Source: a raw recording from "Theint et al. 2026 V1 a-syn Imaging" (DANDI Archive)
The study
Lewy body dementias involve alpha-synuclein aggregates in cortical neurons and impaired visual perception. The authors injected primary visual cortex (V1) of Thy1-jRGECO1a mice with alpha-synuclein pre-formed fibrils, which seed aggregates, or a control solution, and imaged the awake mice through a cranial window over the following months, with and without visual stimuli.

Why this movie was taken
It is one of many recordings made to compare activity between groups and over time. It shows the upper layers of V1 in an awake, head-fixed mouse in front of a black screen, 6 months after injection; the file does not say which injection. The red calcium indicator jRGECO1a brightens in neurons and their processes when they fire; aggregates are not reported. Left: fluorescence. Right: rise above each pixel's baseline (30th percentile in this clip), black 0% to white +70%, smoothed, with dim pixels damped; faint flickering grain is photon noise. The clip covers 59.6 s of a longer recording, 150 frames about 0.4 s apart, each averaging 4 raw frames (10 per second). Pixels are 1.1 µm. Frames were rigidly aligned; motion in depth remains, bleaching is uncorrected, and the view may be rotated or mirrored.

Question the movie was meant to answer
Which cells or processes in this field change in brightness without a visual stimulus, when, how often, and separately or together?

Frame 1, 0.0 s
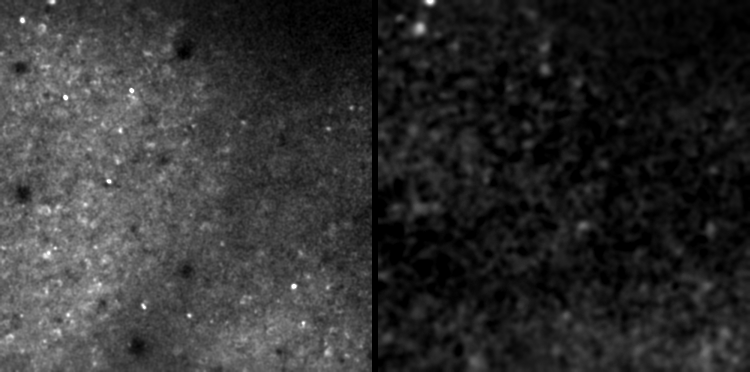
The tissue is the upper layers of primary visual cortex, where a dense felt of axons and dendrites (neuropil) surrounds scattered cell bodies. In Thy1-jRGECO1a mice mainly excitatory neurons carry the sensor. Spikes open voltage-gated calcium channels, calcium binds jRGECO1a, and brightness rises quickly, then decays over some hundreds of milliseconds, so single spikes may blur into these 0.4 s averages. With only a black screen in view, activity should come mostly from recurrent cortical input, thalamic drive and arousal or movement. The experiment asks whether neurons fire alone or together, and ultimately whether seeded alpha-synuclein alters this; one clip of unknown injection cannot tell.

At this moment most of the field sits near baseline. The neuropil glows diffusely in the raw image with few clearly outlined somata, and the rise map is mostly grain. Two compact sites near one corner stand well above baseline, suggesting locally active cells or processes, although motion in depth could mimic this in a single frame. Neuropil along one margin is very faintly raised. Sharp bright puncta without a matching rise are probably sensor accumulated in lysosomes, or lipofuscin, rather than firing cells. The round dark gaps are probably blood vessels cut across, and the dim corner may lie beneath a surface vessel.

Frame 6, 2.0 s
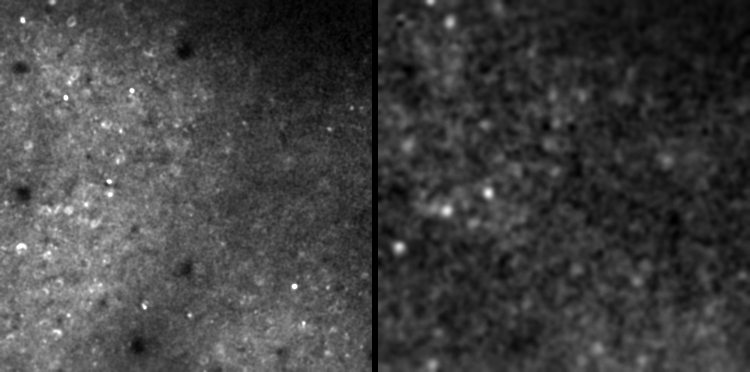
The network moves from isolated firing to a looser, shared rise in activity. At 0.4 s a single cell body far from the initially active corner brightens strongly, then returns close to baseline by 0.8 s, as expected for a brief spike burst followed by calcium clearance. The neuropil also lifts weakly at 0.4 s and is quiet again at 0.8 to 1.2 s, while a cell near the corner is bright again at 0.8 s.

From 1.6 s the neuropil brightens faintly across much of the field. One soma peaks then and fades by 2.0 s, as three others nearby brighten strongly, one already rising at 1.6 s. These neighbours are therefore active within the same second but not in lockstep. Several appear as rings or crescents, as expected for sensor excluded from the nucleus. Shared recurrent input or a change in arousal probably drives this; a depth shift could add to the diffuse rise, but explains the staggered single-cell events less well.

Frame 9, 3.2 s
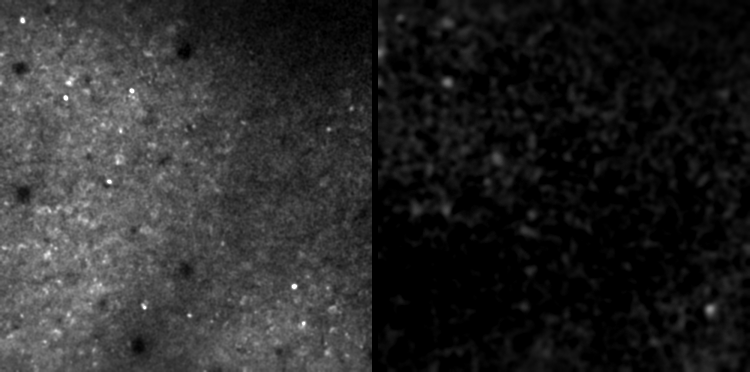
The shared episode ends within about a second, and the network falls quiet while a few cells take their own turn. The three neighbouring somata strengthen a little further at 2.4 s, dim steeply together by 2.8 s and are near baseline or only weakly raised by 3.2 s. This close offset suggests that shared drive stopped, leaving calcium to be pumped out and released from the sensor.

A distant cell, silent at 2.0 s, switches on at 2.4 s, holds through 2.8 s and is fading at 3.2 s. It therefore joins late and outlasts the group. A weaker cell between them also rises at 2.4 s and fades after 2.8 s, and another small site lights up at 3.2 s.

The neuropil declines from 2.4 s and drops sharply at 3.2 s, probably because synaptic and axonal activity subsides. The stable bright puncta argue against a large depth shift, but a small one could deepen this drop.

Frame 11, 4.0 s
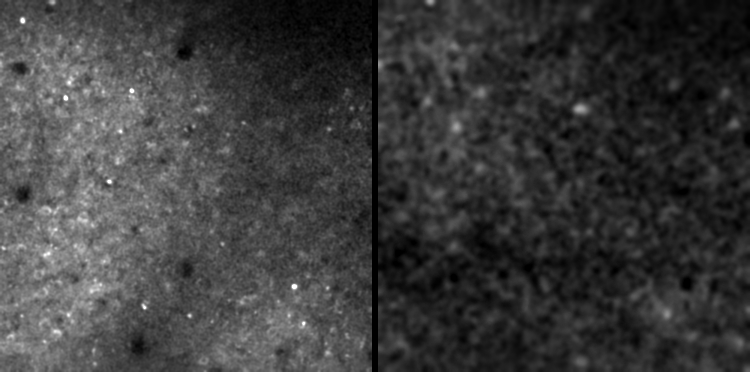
The network passes from near silence to a second field-wide rise within one 0.4 s step. At 3.6 s the neuropil sinks lower still, and the two compact sites lit at 3.2 s have gone dark, consistent with brief bursts followed by calcium clearance. A different site, probably a soma, switches on at 3.6 s while almost all others are dark. It stays bright at 4.0 s, so its activity precedes the shared rise and continues into it.

At 4.0 s the neuropil brightens by about 12% across most of the field, and a few weaker compact sites join. The three neighbours from the first episode do not clearly stand out, so the visible participants differ. Returning recurrent input, or a change in arousal, could depolarise many axons and dendrites while bringing few cell bodies to fire strongly. The static fine texture and the stable puncta look much the same before and after, so a large depth shift is unlikely to explain the rise; a small contribution cannot be excluded.

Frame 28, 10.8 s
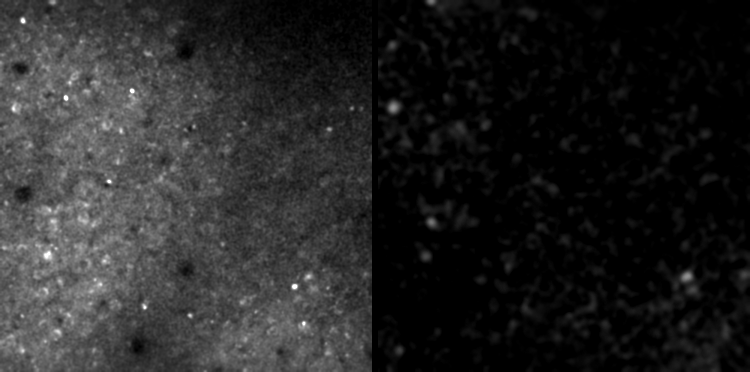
The network passes through two strong shared rises, the second carrying the most intense somatic firing so far. The first peaks at 4.4 s, with neuropil about 8% above its usual level and a thin process at the densely labelled margin lighting up, probably a dendrite; it has subsided by 4.8 s. One soma then fires from about 6.0 s, joined at 6.4 s by a second, well separated, while the neuropil stays modest, so strong somatic firing does not need a field-wide rise. By 7.2 s one is near baseline and the other is dim and ring-like, consistent with calcium clearing after a spike burst.

From 7.6 s the neuropil brightens broadly and stays raised, at varying strength, until 10.4 s. The ring-like cell is quiet at 8.4 s but fires strongly again from 9.2 to 10.0 s, now with several other dispersed somata. One of these, intense at 9.6 s, has thin processes brightening beside it, probably its dendrites carrying calcium from back-propagating spikes. Partners thus change between bursts, which suggests shifting recurrent input rather than a fixed ensemble.

A small cell next to that soma, active around 7.2 s, fires as it fades at 10.4 s. By 10.8 s the neuropil has dropped about 12% in one step and most somata are quiet.

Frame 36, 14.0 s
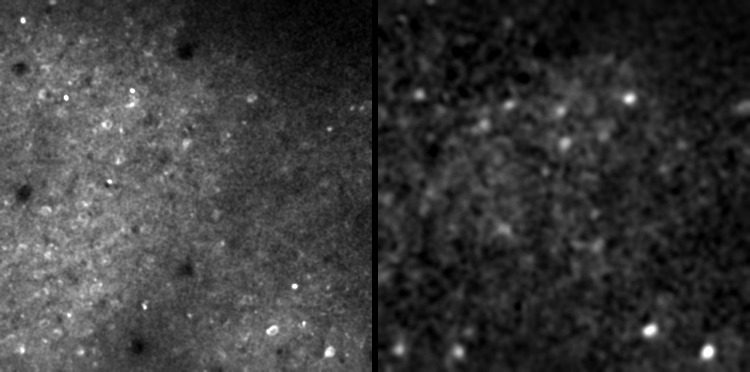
The network stays quiet for over a second, fires in small groups, then enters another shared rise that recruits more cell bodies. The neuropil falls further at 11.2 s, to about the level of its earlier low at 3.6 s, and lifts weakly at 12.4 s as a few separate somata brighten. By 12.8 s the neuropil has dropped and most of these have faded, but one soma is brighter still and a margin soma joins it, so spiking in these cells probably continued as shared input waned.

A different soma is active almost alone at 13.2 to 13.6 s and has gone quiet by 14.0 s. A cell near the opposite corner is weakly raised at 13.6 s and becomes intense at 14.0 s, so it leads the shared event. Then, within one step, the neuropil brightens broadly by about 10% and several dispersed somata join, including a ring-shaped neighbour of that leading cell. Returning recurrent drive or a change in arousal probably brings them to threshold together. The fine texture changes little, so a small depth shift could add to the diffuse signal but hardly explains intense single cells.

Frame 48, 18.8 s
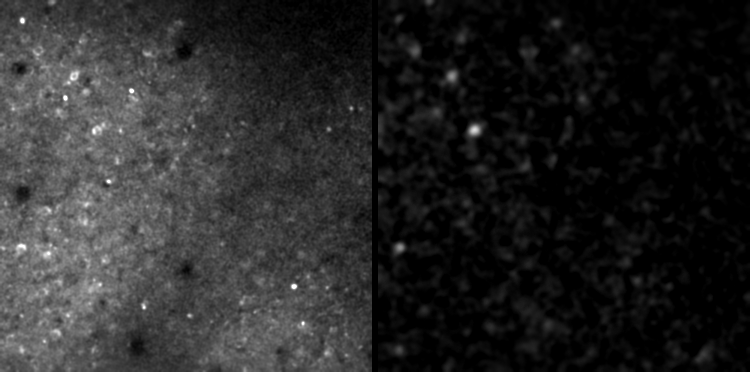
The network sustains this shared rise for about 4.5 s, passing strong firing from one small group of cells to another. The leading cell has already dimmed at 14.4 s and partly recovers at 14.8 s, when its ring-shaped neighbour is fading and two somata along the adjacent margin peak. From 15.2 to 15.6 s an intense cell near the opposite corner fires with several other cells, including a tight central pair at 15.2 s; by 16.4 s it is nearly quiet and a separate pair is bright, one of which dims and brightens again at 17.2 s.

One central soma stays active from 14.0 to 16.0 s and fires its strongest burst at 17.6 s, so some cells return while most change. At 18.8 s one cell is bright right beside a neighbour that was strongest at 18.0 s, showing that adjacent neurons fire separately.

The neuropil declines slowly to 18.0 s, lingering longest on the side with denser labelling, lifts briefly at 18.4 s, then drops about 7% in one step at 18.8 s. Prolonged recurrent drive or arousal probably underlies this; the abrupt end suggests that the drive stopped, although small depth shifts could modify the diffuse signal.

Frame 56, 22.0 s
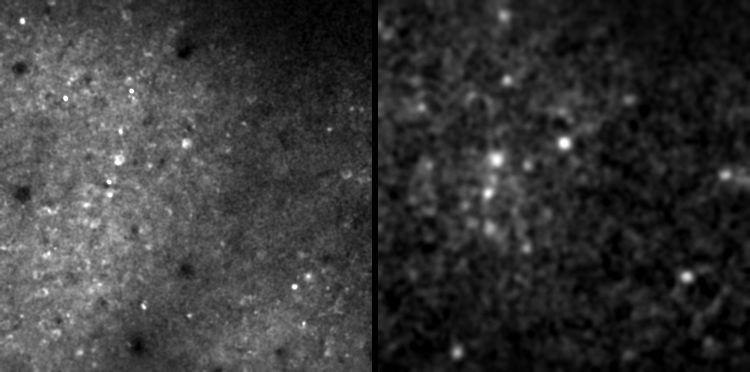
The network rests for about two seconds while a few neurons keep firing, then enters another shared rise that recruits a tight local group. From 18.8 to 20.8 s the neuropil stays low. A crescent-shaped soma at the margin of the densely labelled side is bright until 19.2 s, dims at 20.0 s and is bright again at 20.4 to 20.8 s, so it probably fires repeated bursts without field-wide drive. It is quiet by 21.6 s, when others join.

Two central neighbours light up at 20.8 s. One fades, while the other strengthens through 21.6 s to become intense at 22.0 s, again leading the shared rise. By 21.6 s the neuropil has brightened and two widely separated somata are intense; both weaken by 22.0 s. In a nearby cluster, one of two adjacent cells fades as its partner and a third cell strengthen, with neuropil raised around them. Shared input therefore probably sets a permissive window, while local input decides who fires and when. A small depth shift may add to the diffuse rise.

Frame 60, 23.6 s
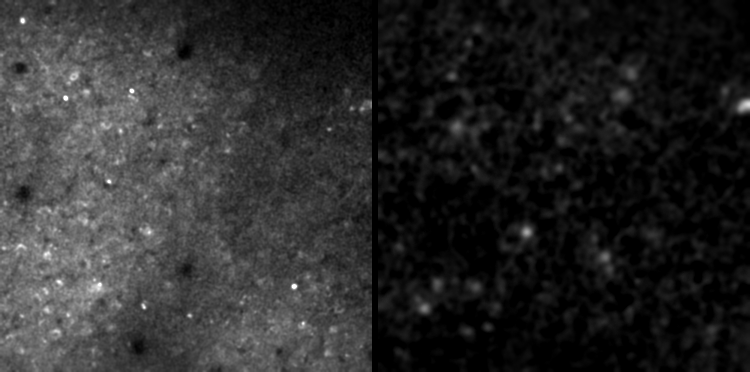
The shared episode ends in two stages: the recruited cells stop first, while the surrounding neuropil swells once more before dropping over a second later. By 22.4 s the central leading cell has weakened and the tight local group has dimmed sharply, while a ring-shaped soma at the sparsely labelled margin reaches its brightest, then fades by 22.8 s. The diffuse neuropil signal dips slightly at 22.4 s but climbs again through 23.2 s, so it does not simply follow these somata; axons and dendrites of cells outside this plane probably sustain it.

Within that second swell, a soma on the densely labelled side fires intensely at 23.2 s and is only weakly raised at 23.6 s, as expected for a short burst. A small site nearby is active at 22.8 to 23.2 s.

At 23.6 s the neuropil drops about 6% in one step, though not to its lowest level, probably as shared drive ends. Yet another margin cell, modestly raised at 23.2 s, becomes intense, and a few dispersed cells are weakly active. Strong firing again occurs without field-wide drive.

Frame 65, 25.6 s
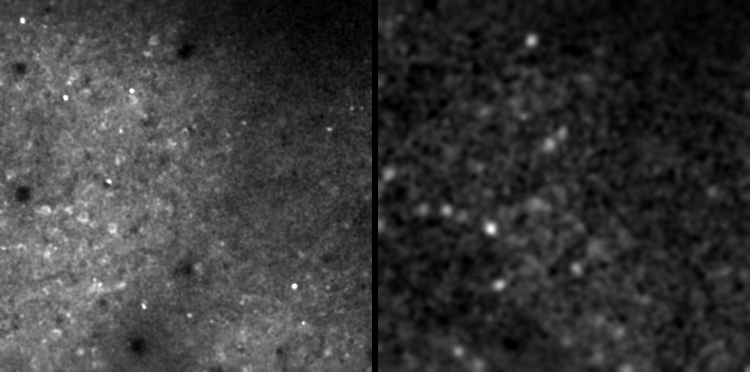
The network goes quiet, then rebuilds activity cell by cell before a broad shared rise returns. By 24.0 s the intense margin cell and most of its dispersed companions have faded, as expected after brief bursts, and neuropil stays low. From 24.4 s neuropil lifts modestly, by 24.8 s only on the densely labelled side, where a margin soma already rising at 24.4 s becomes bright; it stays so through 25.2 s and is fading at 25.6 s.

A soma beside a probable vessel is moderately raised at 24.8 s, intense at 25.2 s with a weaker ring-shaped neighbour, and dim by 25.6 s, while neuropil is not strongly raised around its peak. A row of somata on the densely labelled side starts weakly at 25.2 s and strengthens at 25.6 s, one intensely, as neuropil brightens about 6% across most of the field. Staggered onsets within this local group suggest partly common input reaching cells of differing excitability. A central pair, raised at 24.8 s but not at 25.2 s, returns. A depth shift could contribute to the diffuse lift.

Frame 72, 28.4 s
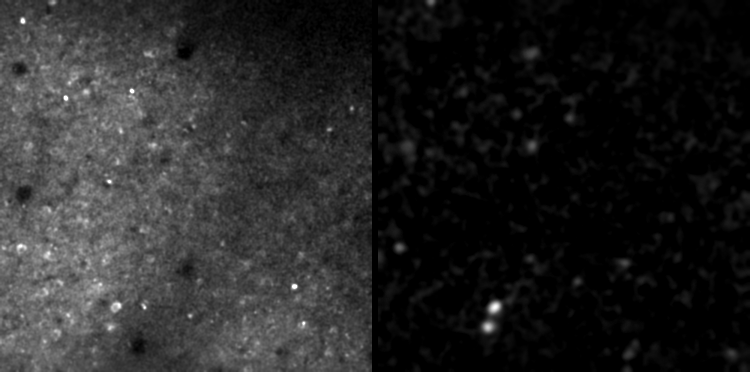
The network reaches one of its largest shared rises, falls quiet in steps, then concentrates firing in two adjacent cells. Neuropil peaks at 26.0 s, about 12% above its usual level, while the most intense soma in the row stays bright. By 26.4 s that soma has dimmed sharply and neuropil has fallen by more than half of its rise, but it holds there through 26.8 s and drops only at 27.2 s, so the diffuse signal again outlasts the local group by close to a second. During this tail another soma on the densely labelled side fires intensely at 26.8 s, and a ring-shaped soma elsewhere on that side is active from 26.4 to 27.2 s, so different cells carry the later phase.

At 27.6 s several dispersed cells brighten together with little neuropil signal. Most weaken by 28.0 s, as expected after short bursts. Among them are two neighbours near a probable vessel: one dims at 28.0 s while the other persists, then both become intense at 28.4 s, as neuropil reaches a low. They probably share local excitatory input but respond unequally. A depth shift may exaggerate the neuropil drop, but would hardly brighten only this pair so strongly.

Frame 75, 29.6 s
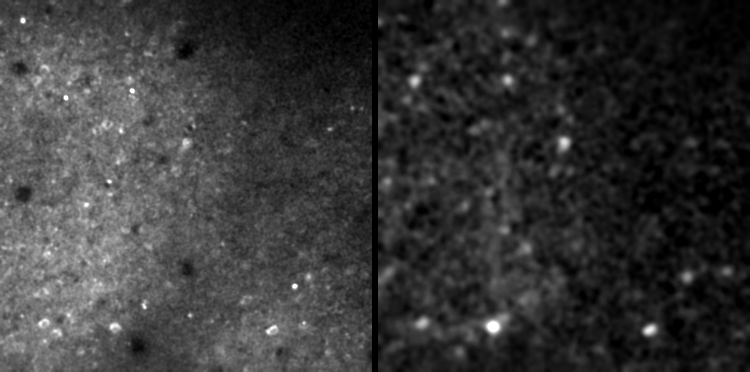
The network lets one local pair fall quiet, then starts another shared rise that brings in mostly different cells. Both neighbours near the probable vessel dim sharply by 28.8 s, as expected once a burst stops and calcium is cleared. A few somata on the densely labelled side are then weakly active while neuropil stays low, and they have faded by 29.2 s.

At 29.2 s neuropil begins to lift, and a central soma and one at the densely labelled margin switch on. Both persist as the neuropil brightens further at 29.6 s, strongest on that side. Two widely separated somata then become intense in one step, one of them ring-shaped. The other lies against the site of the quieted pair but slightly offset, so it may be an adjacent neuron rather than the same one firing again. Returning recurrent drive or arousal probably brings cells to threshold at different times. A small depth shift could add to the diffuse lift.

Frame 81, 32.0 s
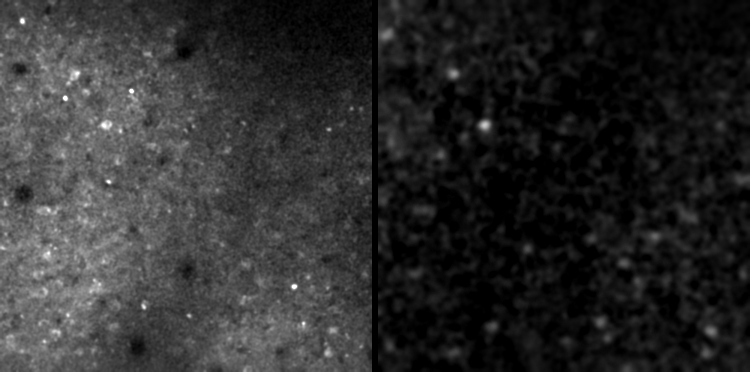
The network holds a weakened shared rise while two neighbouring cells keep firing, then, after a brief dip, lifts again with a different pair before falling quiet. Neuropil eases only a little through 30.4 s and the ring-shaped soma is largely quiet, but the intense soma beside the probable vessel stays bright through 30.4 s, longer than a single short burst would last, so it probably keeps spiking. A neighbour joins at 30.0 s, peaks at 30.4 s and outlasts it at 30.8 s, when the neuropil dips; both have largely faded by 31.2 s.

Neuropil then rises again at 31.2 to 31.6 s, as strongly as at 29.6 s, as two somata beside another probable vessel, at the densely labelled margin, switch on together. The outer one is at its peak at 31.2 s and weakens as its partner strengthens at 31.6 s. Again, neighbours overlap without matching, consistent with partly shared local input. At 32.0 s both are quiet and two other somata on that side are active. Neuropil drops steeply there but stays faintly raised on part of the sparser side; a slight tilt or depth shift could produce that unevenness.

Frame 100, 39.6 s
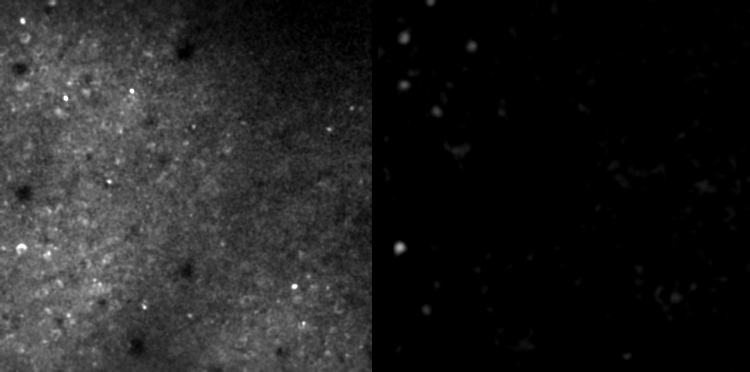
The network falls quiet, passes through two more shared rises with changing participants, then drops in one step to its deepest low yet and reactivates a few cells. At 33.2 s neuropil is low; the soma bright at 32.0 s, which had peaked at 32.4 s, is weak, while a central cell and a distant margin cell fire. At 34.4 s neuropil brightens broadly, mostly on the densely labelled side, with one strong soma that had led the row at 25.6 s. By 36.0 s this has subsided, yet two other separated cells are intense.

A second neuropil lift, from 36.8 s and strongest at 37.6 s, accompanies an intense soma at the densely labelled margin at 37.2 s, the same cell that burst at 20.4 s. By 38.4 s that cell is dark and neuropil has fallen about 12% within 0.4 s. The stable puncta barely change, so laser dimming or a large depth shift is an unlikely cause; shared drive probably stopped. By 39.6 s the raw neuropil has regained nearly half of this loss, although the rise map still shows it at its floor, and the margin soma returns with several dispersed cells on that side. Individual excitability or local input probably triggers this reactivation, since the field-wide signal is still low.

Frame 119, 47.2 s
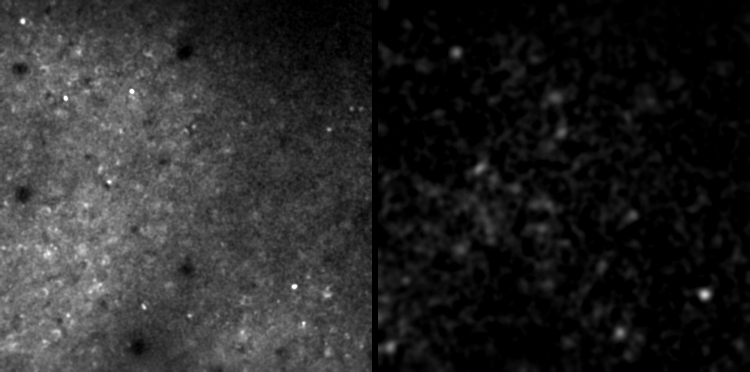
The network fires in one more small local group, falls almost completely silent, then recovers through brief shared rises separated by fresh silences. The margin soma intense at 39.6 s is weaker at 40.8 s, when two nearby cells and the neuropil around them are raised, consistent with input shared by that neighbourhood.

By 42.0 s somata and neuropil are both dark, as deep a quiet as at 38.4 s, probably a pause in recurrent drive. The puncta persist at normal brightness, which argues against overall dimming. At 43.2 s neuropil returns weakly, mainly centrally and on the sparser side, with few strong somata, but it has collapsed again by 43.6 to 44.0 s. At 44.8 s it is still weak while a few central cells fire.

Neuropil peaks again at 45.6 s, strongest on the sparser side, where a margin soma turns intense; it is still intense at 46.0 s, when one beside a vessel joins it. By 46.8 s both are quiet and neuropil has collapsed once more. At 47.2 s a new, small lift lies toward the denser side and the sparse-margin cell's neighbour is bright instead. Different local inputs probably take turns, although tilt could mimic the change of side.

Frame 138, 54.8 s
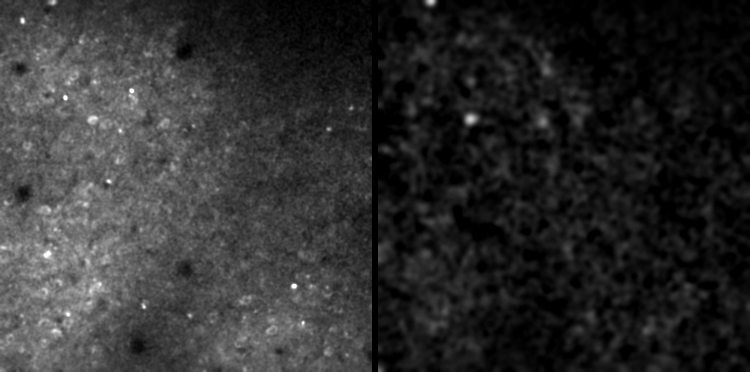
The network alternates quickly between strong shared rises and near silence. Neuropil is raised across most of the field at 48.4 s and peaks at 48.8 s, about 9% above its usual level, with few strong somata. By 49.2 s it has dropped, yet a soma at the densely labelled margin, beside a probable vessel, fires intensely until 50.0 s. After a brief neuropil lift at 50.8 s, one soma with a few weaker sites is active against low neuropil at 51.2 s. At 51.6 to 52.0 s somata and neuropil are both dark, the longest of the deep silences.

Activity then returns abruptly rather than gradually. By 53.2 s neuropil has climbed to about 8% above its usual level, strongest around one end of the densely labelled side and the adjoining sparser side. It weakens, collapses at 54.4 s, then brightens broadly in one step at 54.8 s as one soma becomes intense. A site at the field's edge, also bright at 48.4 s, brightens with it, so some participants rejoin successive shared rises. Returning recurrent drive or arousal probably brings these cells to threshold; a small depth shift may add to the diffuse signal.

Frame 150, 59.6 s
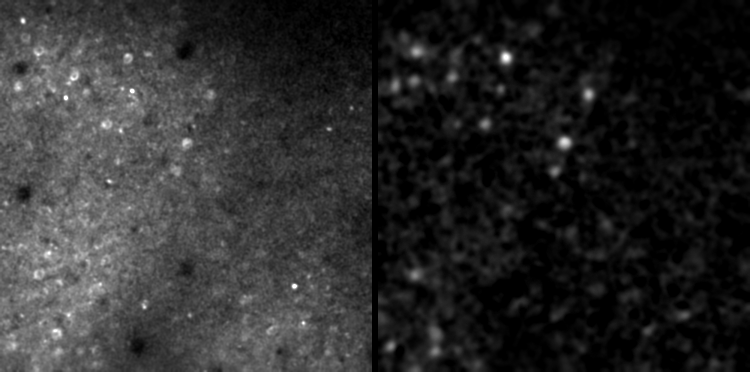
The network drops out of its shared rise, then rebuilds gradually into another that passes from one local group to a second, larger one. The intense interior soma is already quiet by 55.2 to 55.6 s, while neuropil dips and briefly recovers. A sparser-margin soma fires intensely at 56.0 s. By 56.4 s neuropil on the densely labelled side is low, yet one margin soma there fires strongly almost alone; it is the same cell that burst near 20, 37 and 40 s.

Only scattered sites follow, but neuropil climbs steadily from about 57 s. At 58.8 s it is broadly raised, most on the densely labelled side, and a small margin cluster and a distant soma join. By 59.6 s these have faded or weakened and neuropil has eased from its 59.2 s peak, while about ten other somata, several ring-shaped, are active in another part of the densely labelled side. Several of them were already on at 59.2 s, and the strongest began at 58.8 s. Shared drive probably reaches differently primed neighbourhoods in turn, although a slight texture change means that a depth shift could help reveal the rings.

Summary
Excitatory neurons of V1 fired in brief bursts, loosely coupled to shared rises in the surrounding axons and dendrites. With no stimulus but a black screen, recurrent cortical input and arousal probably drove both; neither was measured. Spikes raise calcium, and most somata brightened and dimmed within about a second as it was cleared.

Neuropil rose near 2, 4.4, 7–10, 14–18, 21–23, 26, 29–32, 35, 37.6, 40, 43, 45.6, 47.6, 48.8, 51, 53, 55 and 57–59.6 s. The largest rises, 8–12% above a slowly falling trend, peaked at 4.4, 26.0, 48.8 and 53.2 s; the longest (14–18 s) passed firing between small groups. The deepest quiet, about 12% below trend, came at 38.4, 42.0 and 51.6–52.0 s. Strong somata also fired with neuropil not raised (6.4, 23.6, 28.4, 49.6, 56.4 s). The sharp puncta kept their brightness while neuropil changed, which argues against laser dimming or large depth shifts; small shifts may still exaggerate some changes. Overall brightness fell about 12% over the clip, probably by bleaching or slow drift, so later lows look blacker in the rise map. The edge site seen at 0.0 s brightens and dims at a fixed position, so it is probably a cell or process cut by the border.

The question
Largely answered for bright events. Dispersed somata, occasional dendrite-like processes (4.4, 9.6 s) and diffuse neuropil all changed without a stimulus. Neuropil peaks came a median of 2.6 s apart. About 80 compact sites, mostly somata, gave about 170 clear bursts of typically 0.4–1.6 s, alone (23.6 s, strong margin cell), in neighbouring pairs (28.4 s) or in larger groups (59.6 s). Nearly half of the sites burst once, but others returned: one densely labelled margin soma burst about nine times (near 2, 6, 19, 20, 35, 37, 39.6, 41 and 56 s) and another about six. Bursts favoured shared rises: about half began with neuropil more than 3% above trend (31% of the clip), and a tenth with it more than 3% below (26%).

Weak events and spike order remain uncertain, because they lie near the noise, depth shifts can mimic them and 0.4 s averaging hides order. One clip of unknown injection cannot show an alpha-synuclein effect.

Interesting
1. Single somata sometimes preceded shared rises (3.6, 13.6–14.0 and 20.8–22.0 s). Over the clip, however, bursts were not more common just before abrupt neuropil rises, so leading may be chance. Confidence in true leaders is low. Test lead times cell by cell over the whole recording, then stimulate candidates holographically.

2. Neuropil and local firing sometimes came apart: neuropil outlasted local groups by about a second at 22.4–23.2 and 26.4–26.8 s, and somata fired without it at 28.4 s. Axons from cells outside the plane may carry the tail. Confidence is moderate, limited by depth motion. Test with multi-plane imaging, a calcium-independent reference label, and pupil and running records.

3. Neighbours overlapped without matching (25.2–25.6, 28.0–28.4, 31.2–31.6 s), suggesting partly shared input and unequal excitability. Confidence is moderate for the staggering, low for its cause. Test with faster imaging and distance-dependent correlations after neuropil subtraction, then paired recordings.

